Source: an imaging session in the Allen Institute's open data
# Cells that fire in the gaps: how resting visual cortex can see without becoming more active

When this mouse sat still and a high-contrast pattern appeared, the excitatory cells imaged in its upper visual cortex became, on average, no more active in total. Some switched on, others switched off, and the sum stayed at 95% of its level in the brief blank gaps between patterns. The pattern was nevertheless well represented, because the set of active cells had changed. When the mouse ran, the same patterns raised the total by half.

Much of the subtraction came from about one cell in nine. These neurons fired in the gaps and fell quiet when a pattern came on. Some had a receptive field in negative: a region of the screen where a stimulus silenced them, lying just where it excited their neighbours.

## The circuit and the experiment

Layer 2/3 of primary visual cortex receives visual signals from layer 4 and the thalamus, mixes them with local inhibition and with signals about the animal's state, and passes the result to other cortical areas. In this four-month-old female mouse, excitatory neurons of the upper layers (the Cux2 population) made the calcium indicator GCaMP6f. A two-photon microscope followed 994 cell bodies for 68 minutes, about eleven times a second. They lay at four sites, here called A to D, each with one plane listed at 142–156 µm deep and another at 230–250 µm. "Activity" below means firing inferred from calcium, which misses many single spikes.

The mouse had no task and was free to run on a disc. For ten minutes, most of them spent running, small striped patches flashed at 81 screen positions. Then came 1,500 drifting gratings, presumably filling the screen, each lasting one second and followed by 1.25 seconds of grey. They combined four orientations, five spatial frequencies (0.02 to 0.32 cycles per degree, coarse to fine) and five drift rates (1 to 15 Hz). The mouse ran through 774 of these trials, typically at 36 cm/s, and was still for 549.

The standard properties were present. Responses began within about a tenth of a second, 59% of cells were sensitive to patch position, and 73% distinguished among gratings. Each site looked at its own part of the screen.

## 1. One cell in nine prefers the blank screen

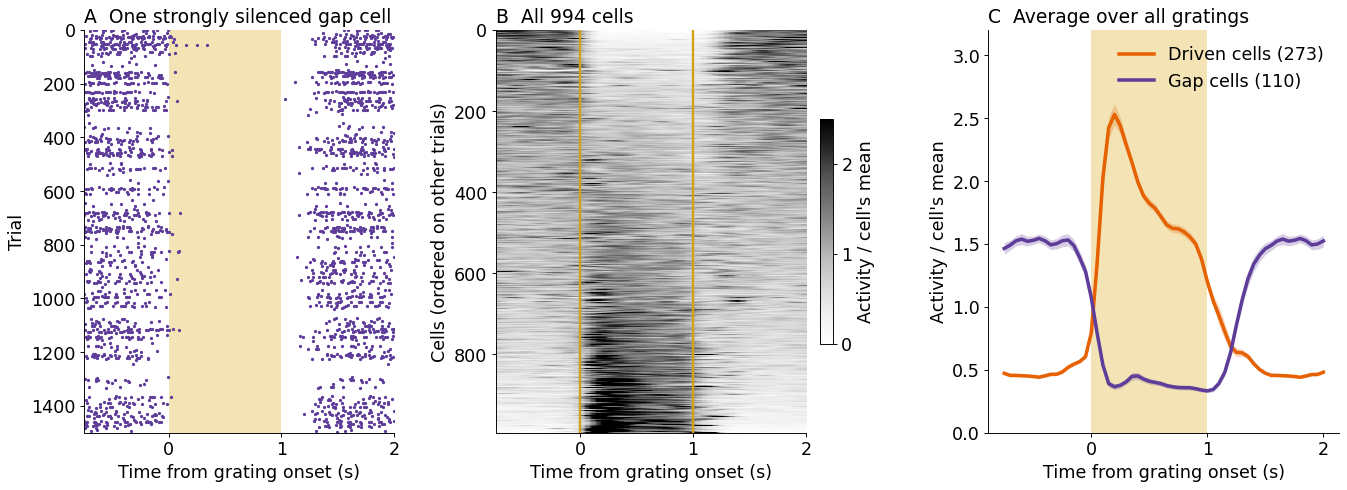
Averaged over all gratings, 273 cells (27%) at least doubled their activity. I call these driven cells. Another 110 (11%) lost at least half of theirs, and I call these gap cells. No cell qualified as a gap cell when stimulus times were scrambled. The two groups are the ends of a continuum (panel B), so the names do not imply separate cell types.

The typical gap cell fell to 28% of its grey-screen activity, and 18 fell below 10%. Panel A shows an extreme case, with a dot for each moment of strong activity. Gap cells supplied 36% of all activity on the grey screen, although that share is inflated by the fact that suppression is easiest to detect in active cells.

Suppression was quick. Fluorescence began to fall within about 0.1 s of grating onset; the slightly earlier fall in the figure is a blurring effect of inferring spikes from calcium. Activity was halfway back 0.26 s after the grating ended. Suppression was also broad: every combination of spatial frequency and drift rate held the group to between 17% and 40% of its grey level. There were exceptions, as 16 gap cells had a favourite grating that more than doubled their activity.

These cells were doing more than rebounding from each stimulus. In the blank minute at the end of the session they kept firing at a median 78% of their level in the short gaps. Their suppression repeated on independent trials and occurred both at rest and during running. It was visible in the uncorrected fluorescence of 89% of them, while the surrounding mesh of axons and dendrites, the neuropil, barely changed.

Cells suppressed by contrast have long been known as early as the retina (Rodieck, 1967), so the signal could be partly inherited. Other work also offers a cortical mechanism. VIP interneurons, which release pyramidal cells from inhibition by somatostatin interneurons, are suppressed by high-contrast gratings. Layer 2/3 also holds more pyramidal cells that prefer low contrast than deeper layers do (Millman et al., 2020). Gap cells may be pyramidal cells that depend on this release and lose it when contrast rises. No interneurons were identified here, so this remains a guess.

## 2. Some gap cells have a hole for a receptive field

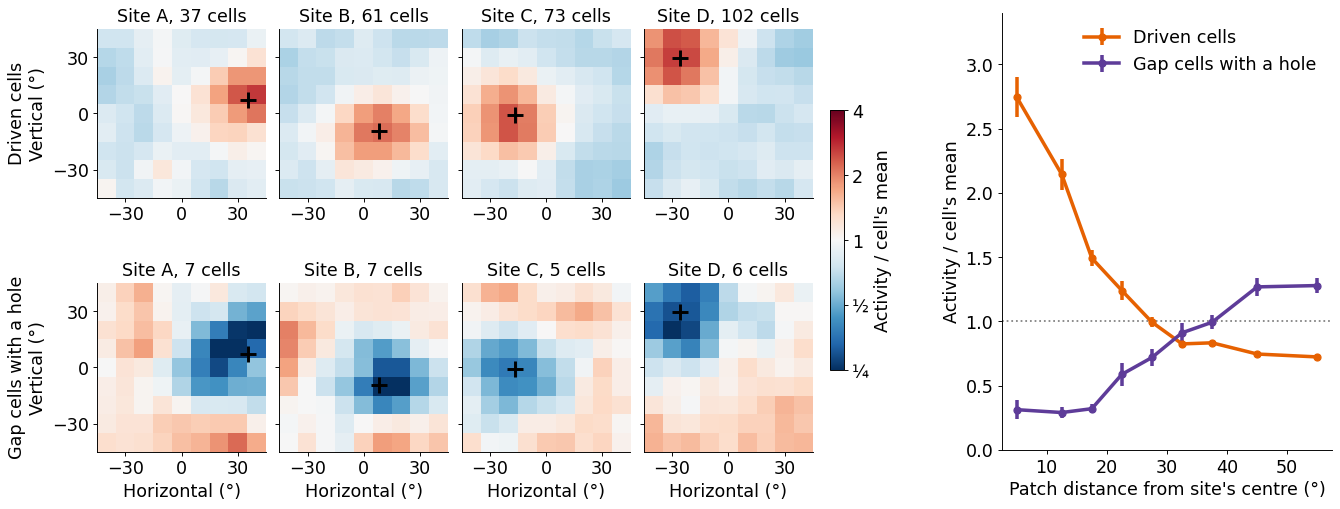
A cell could be silenced by a large grating for two reasons. It might like small stimuli and be inhibited by their surroundings, or it might be suppressed by contrast in the very place it looks at. The small patches gave evidence of both.

Some 15 to 20 gap cells were excited by patches near their site's centre of view, as ordinary surround suppression predicts. Twenty-five were suppressed by those same patches, compared with at most 2% of the driven cells. The rest showed neither effect clearly.

In the 25, a patch within 20° of the centre cut activity to about a quarter of its level during distant patches. The holes followed the cortical map of space. At each site they lay over the region that excited the driven cells (crosses in the figure), while patches at the other sites' centres mostly had little effect. A hole found in one half of the mapping trials reappeared at similar depth in the other half. In 20 of the 25 cells, uncorrected fluorescence fell too, while the neuropil around most of them brightened.

The holes looked wide. Suppression fell to half strength about 29° from the centre, whereas the driven cells' excitation did so at about 16°. But firing cannot fall below zero, which broadens a hole, and in terms of fold change the radii were closer, about 22° and 17°. All these figures include the size of the patch and the scatter among cells. Suppression thus covered a region only somewhat larger than excitation did, as it might if inhibitory neurons pooled the activity of nearby cells. Such a gap cell in effect reports that its part of the scene is empty.

Cells that fire when visual motion stops are sometimes read as signalling a mismatch between running and the motion it should produce, though ordinary tuning combined with running can give similar signals (Muzzu and Saleem, 2021). Across all gap cells, running had no typical effect on grey-screen activity: it more than doubled it in 24 and more than halved it in 32. The 18 most completely silenced cells gained a median 2.9-fold, but that link is partly built in, because a high rate on grey during running makes silencing look deeper. The 18 most silenced at rest gained nothing (0.9-fold). At most a minority behave like mismatch detectors, and gratings that never followed the mouse's movement cannot test the idea directly.

## 3. At rest gratings redistribute activity, and during running they add to it

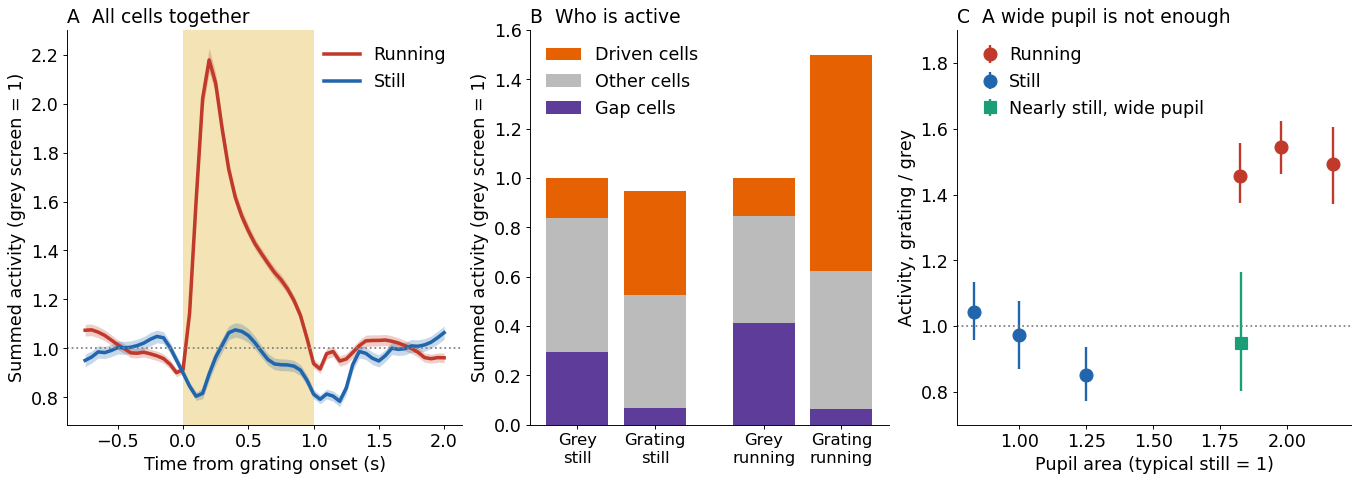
In the still mouse, summed activity during gratings was 0.95 times that on grey (95% interval 0.90–1.02). The driven cells added 26% of the grey-screen total, the gap cells removed 23%, and the remaining cells removed 9%. Yet the pattern across cells identified which of four orientations was on the screen in 86% of still trials. The driven cells alone did just as well. The gap cells alone managed 35%, against 25% by chance, but told grating from grey 92% of the time.

The balance was an average over stimuli and planes. Fine, slowly drifting gratings raised the resting total by up to 60%, while gratings drifting at 15 Hz lowered it by 26–38%. Among the seven well-populated planes the resting ratio ran from 0.5 to 1.6. The circuit therefore does not hold its total at a fixed value.

During running the ratio rose to 1.50 (1.44–1.55), and orientation could be identified in 98% of trials. The ratio rose in every plane, though two stayed below 1. Running did not raise total activity on grey, which was 0.92 times its resting level. It mainly enlarged the driven cells' contribution, from 26% to 72% of the grey-screen total. The difference between states was almost identical in each third of the grating series. It also appeared in uncorrected fluorescence, which rose 2.4% during running and 0.1% at rest.

These ratios refer to the short gaps, which may still carry adaptation from the gratings. In the final blank minute, spent running, the total was about 30% higher than in the gaps, and late gratings exceeded it by only about 15%. A ten-second blank before the series showed no such excess.

Running mattered most at the start of the response. It multiplied the typical driven cell's activity 2.6-fold between 0.1 and 0.3 s, but only 1.5-fold late in the grating. At rest, a small initial rise in fluorescence was cut short, and six of the eight planes dipped below baseline at about 0.2 s. During running that dip was absent.

Arousal, as far as the pupil reveals it, did not explain the change. The pupil had about twice the area during running. But in 56 trials when the mouse was nearly still with a wide pupil, the ratio was 0.95, against 1.46 in running trials with the same pupil size (panel C). Within rest, a wider pupil went with a slightly lower ratio.

Electrical recordings have shown that running weakens surround suppression (Ayaz et al., 2013) and damps the oscillating response that follows stimulus onset at rest (Horrocks et al., 2024). A plausible reading is that a large grating triggers an early wave of inhibition that cancels its own excitation, and that running lets excitation win. Running did not remove suppression in general, since gap cells still fell to 32% of their grey level, compared with 23% at rest. It did change which cells were silenced. Of 108 cells that lost half their activity when judged at rest alone, only 48 did so during running, and 14 were then excited instead.

## 4. Deeper planes prefer finer stripes and are usually more strongly driven

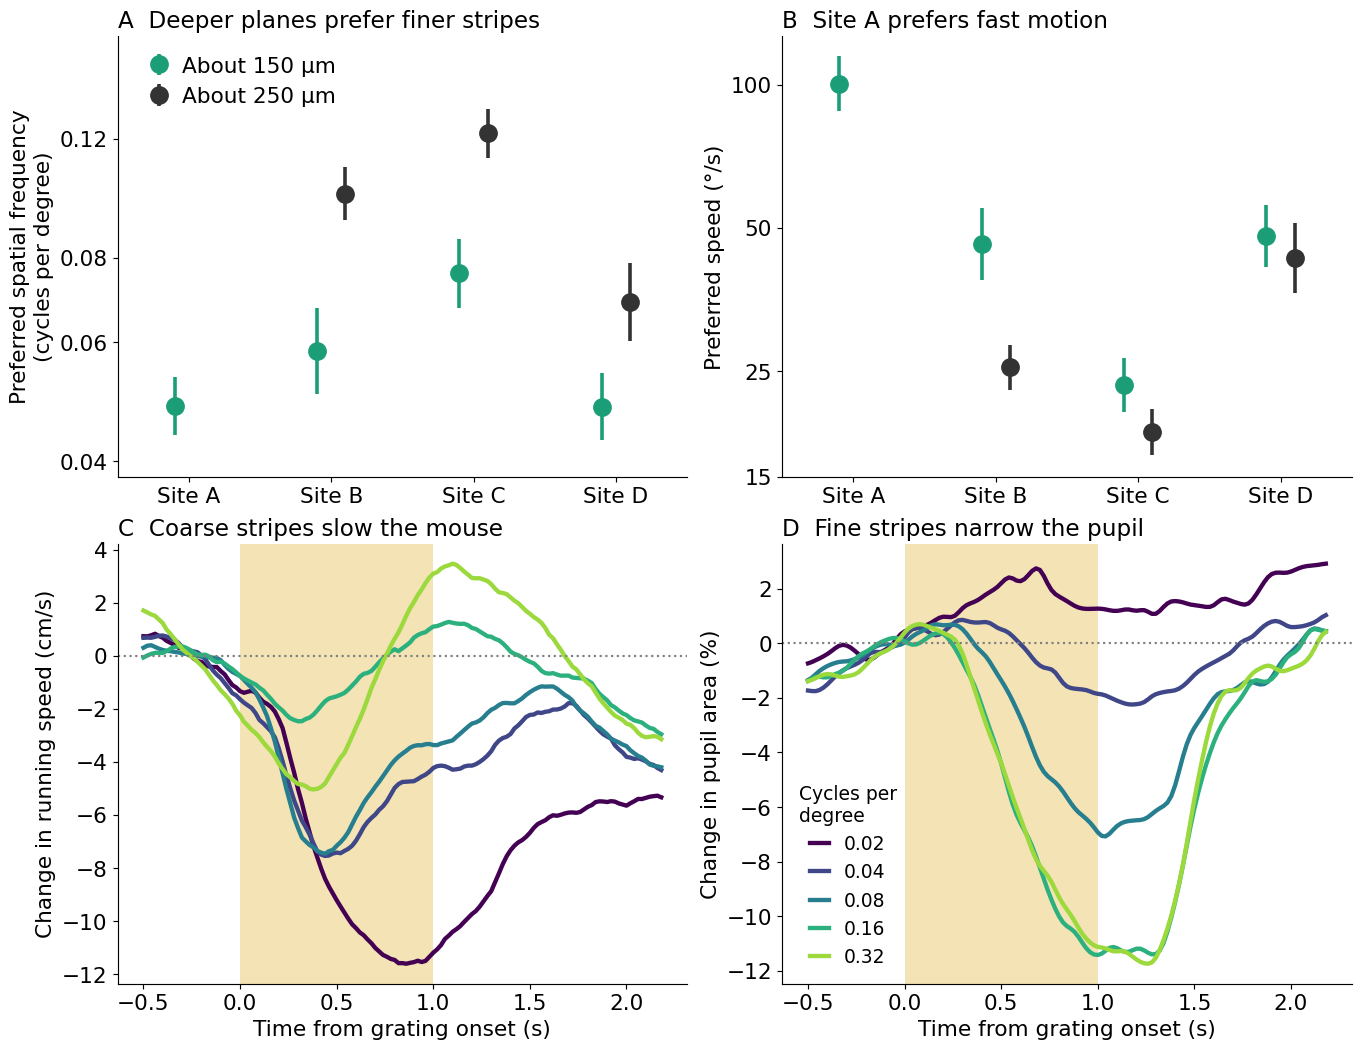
Taken together, the shallow planes leaned towards suppression. Gratings took their summed activity to 0.80 of the grey level at rest and only 1.05 during running. In the deeper planes the ratios were 1.07 and 1.91. Driven cells made up 21% of shallow cells and 36% of deeper ones, while gap cells differed less, at 13% and 9%. Responsiveness is known to rise with depth in mouse visual cortex (O'Herron et al., 2020), possibly because deeper cells receive more feedforward input.

The rule was not uniform. Site C reversed it, with running ratios of 1.7 in the shallow plane and 1.4 in the deeper one. At rest the deeper planes of both B and C were net suppressed, at 0.85, so the deeper average owed much to site D.

Preference for finer stripes was more consistent, appearing in the deeper plane at all three sites with enough cells to compare (panel A). Reliably tuned cells preferred on average 0.059 cycles per degree in the shallow planes and 0.099 in the deeper ones.

Calcium signals were also slower in the deeper planes. Shallow cells reached a quarter of their peak response at a median 0.10 s and deeper cells at 0.18 s. But even on the grey screen, calcium transients in deeper cells peaked about 0.09 s later and took twice as long to fade. That is enough to account for the lag, which therefore does not show which cells fire first.

The depths themselves deserve caution. Site A's deeper plane held only ten cell bodies among many axons, which is odd for the middle of layer 2/3. The two sets of planes clearly differ, but their assignment to depth rests on the session record.

## 5. Sites differ in preferred speed, while neighbours are barely alike

At the same shallow depth, cells at site A preferred motion at about 100° per second, those at B and D about 46 and 48, and those at C about 23 (panel B above). Speeds of 100° per second or more were the favourite of 57% of reliably tuned cells at A and about one in ten at C. Site A stayed the fastest both at rest and during running.

Sites A and C looked at points about 50° apart, so a single field of view would have given a misleading account of this cortex. Regional differences in retinal and thalamic input could underlie the fourfold range. But site A looked towards the edge of the mapped region, and it could lie near a neighbouring visual area or be affected by the screen's geometry.

Within a plane, order was faint. The tuning of cells 15–50 µm apart correlated at 0.067, falling to 0.033 beyond 200 µm and 0.015 between sites. The excess among neighbours was well beyond chance, but tiny beside the 0.63 with which a cell matched itself on separate trials. Cells stacked in the two planes of a site correlated at only 0.03–0.04, with little sign of a column. Gap cells were not detectably clustered.

Weak local clustering has been reported before (Ringach et al., 2016), and shared neuropil light may contribute to it here. Shared preference counted for more than proximity. Similarly tuned cells in a plane fluctuated together from trial to trial at a correlation of 0.068, against 0.009 for dissimilar cells. Yet similarly tuned cells at different sites still reached 0.05, so much of this probably reflects widespread swings in responsiveness rather than local connections.

## 6. Cells keep their roles through the hour

A cell's tuning early in the grating series matched its late tuning nearly as well as two interleaved sets of trials matched each other, with median correlations of 0.50 and 0.53. Preferred orientation agreed between halves in 68% of tuned cells, against 72% for interleaved trials. Most apparent change was therefore trial-to-trial noise. The population pattern from the first third identified orientation as well in the last third (85%) as in its own period (83%).

All 52 gap cells identifiable from the first third alone were still suppressed in the last. Running also left preferences largely intact. Of 185 cells clearly tuned in both states, 155 kept the same best spatial frequency, and 22 of the other 30 shifted towards coarser stripes. These roles are probably set by each cell's connections, with behavioural state adjusting how strongly they are expressed and occasionally turning suppression into excitation.

## 7. Coarse stripes slow the mouse and fine stripes narrow its pupil

Although nothing was asked of it, the mouse reacted to the gratings (panels C and D above). From an average of 39 cm/s, it slowed by 11 cm/s for the coarsest stripes and showed no lasting slowing for the finest. It lost more than half its speed on 26% of the coarsest trials and 7% of the finest. The two reactions diverged about 0.35 s after onset. The braking weakened from 17 cm/s in the first third of the series to 7–8 cm/s later, which suggests a partly habituating startle or pause.

The pupil had the opposite preference. Its area shrank by 11% for the two finest gratings and did not shrink for the coarsest. The constriction nearly vanished at 15 Hz. Separate visual pathways, perhaps through the midbrain, may serve the two reactions, although small brightness differences between gratings cannot be excluded.

The imaged cells gave little warning of what the mouse would do. Beyond what the grating and the running speed already predicted, their early response barely forecast the slowing (correlation 0.11). In the second before 18 starts from rest, activity was about 13–20% above its earlier level, depending on how a start is timed, which is hard to tell from chance. It rose clearly, by 28% or more, only once the mouse was moving. With so few starts, a small advance signal remains possible.

## What this session adds

In this one mouse, the cells that a pattern recruited carried its orientation, while the cells it silenced mainly signalled that something was there. The silencing was fast, stable over an hour and, in some cells, mapped onto visual space. Summed over these planes and gratings, it offset the recruitment at rest, and running tipped the balance towards excitation. Whether downstream areas use the gap cells' silence as a signal, and whether it is imposed by local interneurons or inherited, are questions this recording cannot answer.

